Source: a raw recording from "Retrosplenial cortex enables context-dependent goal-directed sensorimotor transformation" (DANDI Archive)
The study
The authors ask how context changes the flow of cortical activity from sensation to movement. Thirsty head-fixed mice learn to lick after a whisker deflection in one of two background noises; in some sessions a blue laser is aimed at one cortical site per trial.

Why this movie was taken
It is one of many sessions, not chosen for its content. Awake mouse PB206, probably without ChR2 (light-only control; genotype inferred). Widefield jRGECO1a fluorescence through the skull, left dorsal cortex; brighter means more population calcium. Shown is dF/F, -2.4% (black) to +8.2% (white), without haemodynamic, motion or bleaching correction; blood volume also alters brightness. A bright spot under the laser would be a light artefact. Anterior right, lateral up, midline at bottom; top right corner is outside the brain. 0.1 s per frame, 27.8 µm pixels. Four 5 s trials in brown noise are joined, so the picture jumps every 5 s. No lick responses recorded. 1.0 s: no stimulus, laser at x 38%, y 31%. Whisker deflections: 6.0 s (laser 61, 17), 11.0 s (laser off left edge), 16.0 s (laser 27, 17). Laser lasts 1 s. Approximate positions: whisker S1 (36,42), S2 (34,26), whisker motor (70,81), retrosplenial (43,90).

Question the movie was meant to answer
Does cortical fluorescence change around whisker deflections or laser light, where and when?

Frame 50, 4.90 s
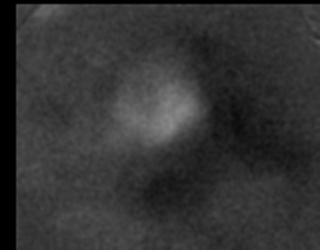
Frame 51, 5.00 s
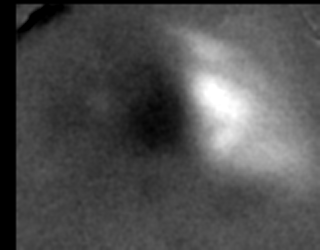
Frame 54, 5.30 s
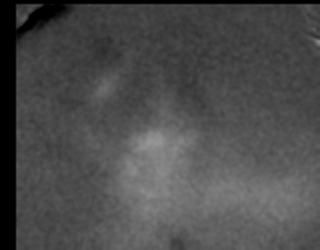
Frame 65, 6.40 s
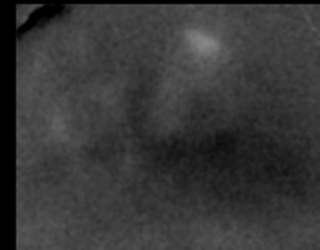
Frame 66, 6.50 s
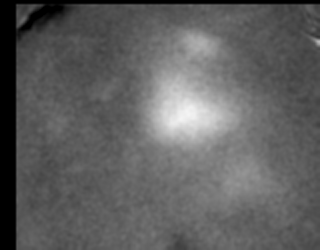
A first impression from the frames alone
A fixed oblique border separates two territories that repeatedly take opposite signs. The frontal band is high with lower cortex behind it at 4.5, 5.0 and 14.2 s. The sign is reversed at 4.9, 11.3 and 17.2 s, with a bright posterior focus and a dark strip where the band lies. The dividing edge stays in similar positions and is sharp at 5.0 s. The notes mention alternation; the stable, area-like edge points to a boundary between cortical areas, with mutual suppression or alternating motor output and sensory feedback. It is not obligatory: both sides are low together in parts of 14.5 and 15.9 s.

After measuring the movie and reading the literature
Neighbouring cortex patches differ but do not oppose
Two neighbouring patches of one mouse's cortex sometimes show one bright and the other dark, but over 200 frames this happens no more often than chance (29 frames against about 31 expected) and the dividing line wanders, so this looks like ordinary, loosely linked areas, although the recordings cannot show the cause.

The claim needs two things: opposite signs more often than chance, and an edge that stays put. Both tests came out against it. Its suggested checks against face and paw video or an individual atlas could not be run.

Opposite signs occur in 29 of 200 frames, against 30.9 from shuffled time courses. Stricter thresholds lean slightly towards opposition, 16 against 13.2 and 4 against 2.7, neither significant. Raw correlations within trials are weakly positive. None of six movies shows an excess, and the other five show fewer than chance. The test detects added opposition as large as the signals, but half that only marginally, so weak opposition remains possible.

The edge wanders. Zero crossings scatter by 200-250 µm and differ between signs, and steepest positions are no more concentrated than on random lines. Across the line, local correlation never falls below 0.70, so this is no sharp barrier.

The pictures themselves are real: at 4.5, 5.0 and 14.2 s the band is brighter, at 4.9, 11.3 and 17.2 s the posterior patch. Only 1 of 300 random lines carries as many strong contrasts, though this line was chosen after looking.

What excerpting and averaging add: the most striking reversal, 4.9 to 5.0 s, is a join between trials. 'Dark' is relative to each pixel's 25th percentile, which can change a sign; trial-centred tests gave the same answer. Averaging to 10 Hz hides faster alternation. Light scatter and smoothing blur edges (inference). Laser spots do not create the map below.

What remains concerns one mouse and two movies. The pair's fast correlation is +0.25 and +0.50, against medians near 0.74 for equally distant pairs. The decorrelation map repeats between movies at r=0.79, and 0.81 without laser periods; in other mice it beats every flipped map in only 2 of 4 movies. The posterior patch has a separate frontal partner in 2 of 2 movies of this mouse and 0 of 4 of other mice. A fixed optical pattern is not excluded. Area names and cause are untested inference.

Whisker-evoked reduction of orofacial cortex is known, but the band fell in only 5 of 11 whisker trials.

The nearest paper opened, PMC5328594, already treats stable mesoscale modules as projection-based, and the source paper computes tongue-jaw and whisker seed maps. Nothing general is left as new. I score this low: real contrasts, probably ordinary parcellation, no demonstrated opposition.

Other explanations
1. Mutual suppression or obligatory alternation: about 5%. Needs more opposite signs than chance: failed in 0 of 6 movies. For: frame 173 and 50-51 pictures; slight excess at strict thresholds (p=0.27); weak negative correlations (-0.08 to -0.19) when the posterior leads by 1-4 frames in main. Against: those lags are +0.24 to +0.52 in the same mouse's second movie. Proof would need spiking or silencing; not available.
2. Whisker-evoked reduction of orofacial cortex (known from this laboratory): about 10%, only for 11.1-11.5 s. Tested on all whisker trials in the 6 movies: the band fell after deflection in 5 of 11, rose in 6; in main it fell after 6.0 s (-0.92) and 11.0 s (-1.89) and rose after 16.0 s (+3.70). At 11.0 s the posterior patch was already 2.8 at 10.9 s. Cannot explain no-stimulus examples at 4.5-5.0 and 14.2 s.
3. Motor output then feedback: about 10% as a contributor. Needs face and paw video, not available. Band-leading lags slightly positive (+0.17, +0.15 high-passed).
4. Artefact: the splice fully explains 4.9 to 5.0 s as a sequence. Movement or blood as the main cause of contrasts: about 5%. Rim and midline markers mostly do not track contrast (r -0.30 to +0.17); top-right flicker does weakly in all four trials (+0.35, +0.11, +0.16, +0.32). No haemodynamic control exists for this clip.

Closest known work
Nearest: PMC5328594, Xiao 2017 (opened, passages): spontaneous mesoscale motifs largely attributed to intracortical axonal projections; lists mouth, nose, barrel and forelimb areas; map boundaries not expected to shift greatly in behaviour. Same: stable modules in spontaneous activity. Differs: spike-triggered maps, not contrast across one border.
PMC13313688 (opened, passages): same dataset; seed correlations among tongue-jaw, whisker and RSC areas. Differs: averaged baseline windows, no border analysis found.
PMC8285666, Esmaeili 2021 (opened, passages): brief decrease in tjS1/tjM1 after whisker deflection, in hit trials of expert mice. Differs: stimulus-locked average; here 5 of 11 single trials fall.
PMC7179949, LocaNMF (abstract only): region-specific widefield signals. PMC3024435 (abstract opening only): optical resting-state connectivity in mouse.
Left as new: nothing general; only the numbers for this pair in one mouse.

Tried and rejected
Corrected from my first version: I said the line beat all 300 random lines; the exact count is that 1 of 300 matched or beat it. I also said the band rose in the other two whisker trials; after 6.0 s it first fell, then jumped at 6.5 s.
Local-correlation minimum across the line: 0.70-0.81 in main, scattered elsewhere. First boundary-map comparison used a loose crop where flipped maps scored up to 0.6; replaced by a tight crop. Negative areas in global-regressed seed maps were not used as evidence of opposition, because regression forces negatives. Seed-map edge position varies by hundreds of µm between trials. The line was not registered individually to other mice, so cross-mouse edge results are weak.

